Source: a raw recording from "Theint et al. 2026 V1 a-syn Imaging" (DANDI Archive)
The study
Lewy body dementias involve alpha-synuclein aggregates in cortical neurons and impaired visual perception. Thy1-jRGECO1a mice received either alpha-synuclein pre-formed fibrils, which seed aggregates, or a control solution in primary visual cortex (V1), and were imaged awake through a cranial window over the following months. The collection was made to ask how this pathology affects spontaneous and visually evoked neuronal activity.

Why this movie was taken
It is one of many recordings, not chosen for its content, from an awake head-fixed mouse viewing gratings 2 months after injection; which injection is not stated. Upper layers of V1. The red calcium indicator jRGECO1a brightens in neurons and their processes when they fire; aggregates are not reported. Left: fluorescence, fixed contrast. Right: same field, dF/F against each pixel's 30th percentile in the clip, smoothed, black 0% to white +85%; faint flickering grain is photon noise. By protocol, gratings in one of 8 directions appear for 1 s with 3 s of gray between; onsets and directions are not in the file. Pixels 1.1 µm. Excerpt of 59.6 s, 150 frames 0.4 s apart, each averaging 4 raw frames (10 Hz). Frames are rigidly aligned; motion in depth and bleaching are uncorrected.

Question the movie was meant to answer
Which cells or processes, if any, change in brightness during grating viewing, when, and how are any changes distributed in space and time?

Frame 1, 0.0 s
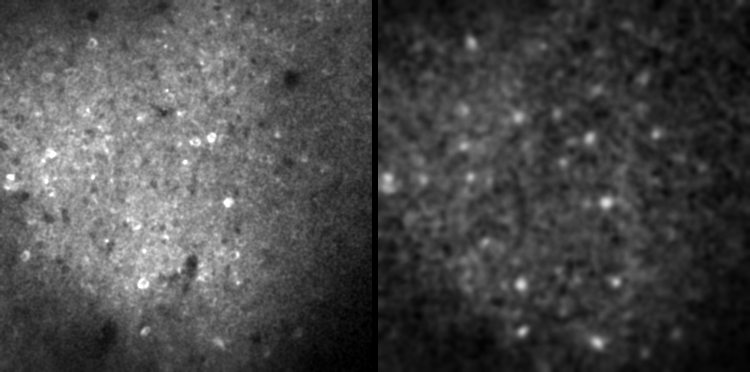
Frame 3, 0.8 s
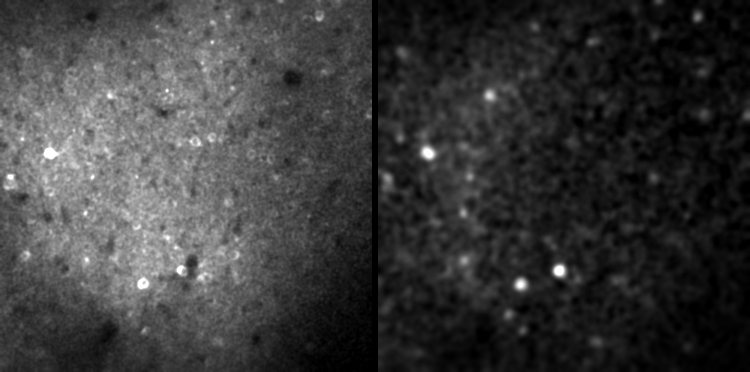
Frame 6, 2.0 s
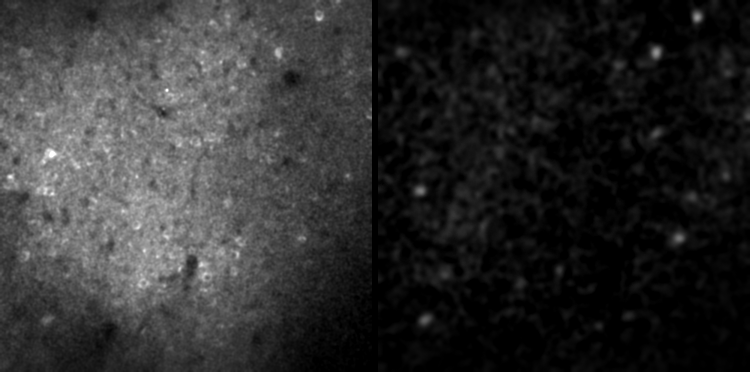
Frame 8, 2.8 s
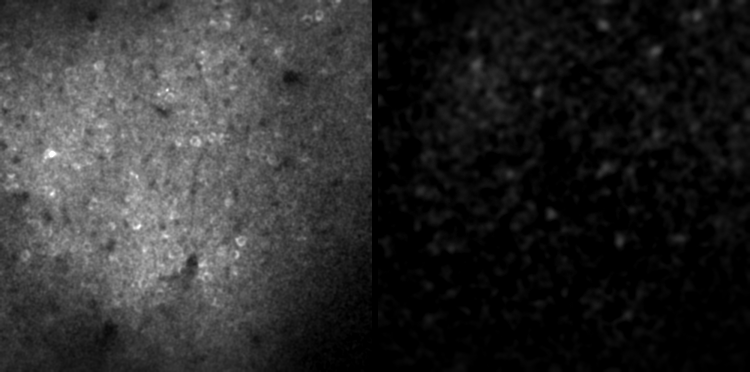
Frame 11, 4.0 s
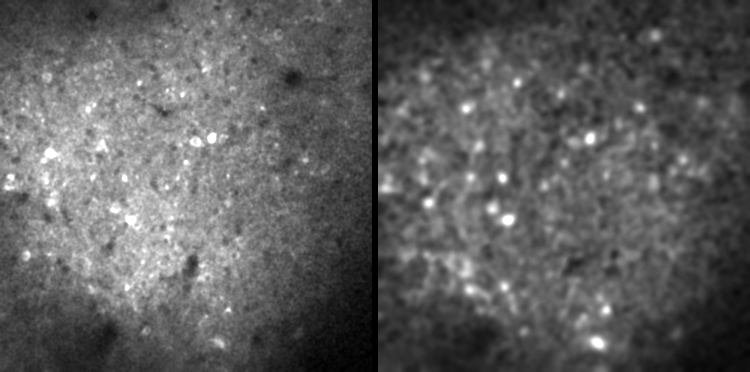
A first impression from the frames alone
The same subsets of neurons seem to return after 32 s, the time for eight directions at 4 s each. Seen in the sampled frames: the cell above the small central gap is active at 8.4 and 20.4 s, then more weakly at 40.8 and 52.4 s. The well-labelled-side cell is active at 4.0 and 23.6-24.0 s, then at 35.6 and 55.6-56.0 s. One neighbour near the tail is active at 4.0, 11.6 and 23.6-24.0 s, then at 35.6, 43.6-44.0 and 55.6-56.0 s. The other neighbour and the lower-margin cell are active at 0.0 and again at 32.0 s. The kymograph cell is strong at 4 and 36, moderate at 24 and 56, weak at 12/44 and 20/52. Inference: eight directions at 4 s each fill 32 s, so a fixed or repeated direction order would produce this and would make the changing membership a tuning sequence rather than random variation. It would also allow relative stimulus labels to be recovered from a file without them. Against it: the kymograph cell is strong at 8 s but barely responds near 40 s, neuropil differs greatly between 4 and 36 s, only about one repeat is visible, I chose cells from unevenly sampled frames, and the well-labelled-side cell also fires in the 6.8 s lull.

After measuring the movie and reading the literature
Grating response patterns tend to repeat every 32 s
In three of five recordings of mice watching moving stripes, from two of four mice, partly the same groups of visual cortex neurons lit up again 32 seconds later, as expected if eight stripe directions came round in a repeating order that nobody has yet checked against the stimulus log.

First, what could not be done: no stimulus log exists in the file, and only 600 of 1500 raw frames were available, so the cause of any repeat is inferred.

Visual cortex neurons prefer particular stripe directions. If eight directions come round in a set order, each neuron should light up again every eight presentations, or 32 s. The 4 s stimulus rhythm is plain and is missing before a black screen.

Of the reader's six cells, two repeat clearly: the one above the gap (r=0.94) and the left-side cell (0.62). The central, left-tail and lower-margin cells are weak (0.29-0.38), because they respond in most cycles, and the right-tail cell does not repeat (-0.05).

The population gives a modest yes. Across 82 separate, grating-locked cells, patterns eight cycles apart correlate at +0.08 against -0.22 and -0.11 at lags 7 and 9 (p=0.02), and the reader's cells are not needed. Five of six available pairs are above zero but only three exceed 0.1. An exact test rejects reshuffled blocks at p=0.0014 to 0.0058. Against this, p varies with cell choice up to 0.056, cruder measures often fail, event counts are not significant (p=0.13) and the left half of the field hardly shows it.

Three of five grating movies, from two of four mice, show the excess: this one, mouse 306 (six of six pairs) and mouse 649 at 5 months (five of seven, weakly). Mice 329 and 13 do not, and neither does the spontaneous movie.

Processing is an unlikely cause. I measured the fluorescence panel, not the scaled dF/F panel; averaging four raw frames and aligning by at most one raw pixel act within 0.4 s and cannot create a 32 s repeat; duplicate frames are absent and residual shift is at most 0.3 px. The excerpt does matter: it holds less than one full repeat, so chance agreement counts for more. Detrending made the control positive and was discarded.

Two attractive extensions failed. The opposite-direction pairing weakens without the lag-8 pairs, fails in mouse 306 and appears marginally in the control. A shared order across mice is not established.

Best explanation: ordinary tuning under a repeating order, about 75% for this movie. The source preprint could not be opened; its record gives the timing but not the order. Ordered gratings with repeatable responses are standard (PMC8397766), and tuned cells are published for this indicator line (PMC6181368). What is left is a practical aid for reusing these files, with no bearing on alpha-synuclein.

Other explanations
1. Order reshuffled every block, with lucky agreement. For: 3 of 6 main pairs are near zero or negative. Against: exact test p=0.0014-0.0058 here, 0.0001-0.0002 in mouse 306, 0.002-0.045 in mouse 649 at 5 months (block edges are assumed at the first analysed cycle). About 17%.
2. Slow arousal, locomotion or bleaching. For: responses are largest in the first 10 s; no behaviour record to test it. Against: drift favours near lags, whereas lag 8 stands above 7 and 9; cycle mean and neuropil were removed. About 5%.
3. Selection of cells by eye: explains the tail and lower-margin cells, not the population result without them.
4. Motion, bleed-through, repeated frames or processing: residual shift at most 0.3 px, no duplicate frames. About 3%.

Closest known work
Nearest: PMC8397766 (opened): mouse V1 two-photon, 12 grating directions 'presented in order' for 8 repeats, between-trial correlation of each neuron. Same: fixed order, cells respond again on repeats. Differs: known labels, GCaMP6s, 12 directions.
PMC6181368 (opened): Thy1-jRGECO1a V1 cells tuned to 8 grating directions over 5 trials; anaesthetised, known labels.
PMC8643497 (opened): fibril-seeded mice, somatosensory cortex; no stimulus-order result in passages read.
PMC3403617 (not opened; search entry): 8 grating directions of 1 s, information in V1 activity after stimulation.
Left as new: only that a 32 s cycle can be seen in these particular unlabelled files.

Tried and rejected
Opposite-direction pairing (1-6, 2-5, 3-8, 4-7): p about 0.005 in the main movie when lag-8 pairs are included, but only 0.020-0.054 without them; not reproduced in mouse 306 (0.066-0.71) and the black-screen control reaches 0.044-0.17. Dropped.
Order shared across mice: best match main to mouse 306 r=0.58, p=0.019, uncorrected for 15 movie pairs; its alignment (shift 3) disagrees with the pairing test (shift 0). The 'main-order' p values in a check for the main movie are circular. Dropped.
Quadratic detrending raised lag 8 in every movie, including the control (p=0.019). Not used.
Frame-lag shift null breaks shared fluctuations, so its p is too small. Not used.
Raw vectors without neuropil subtraction: p 0.06-0.37. In mouse 306 the response phase is ambiguous: two opposite phases give lag-8 excess.

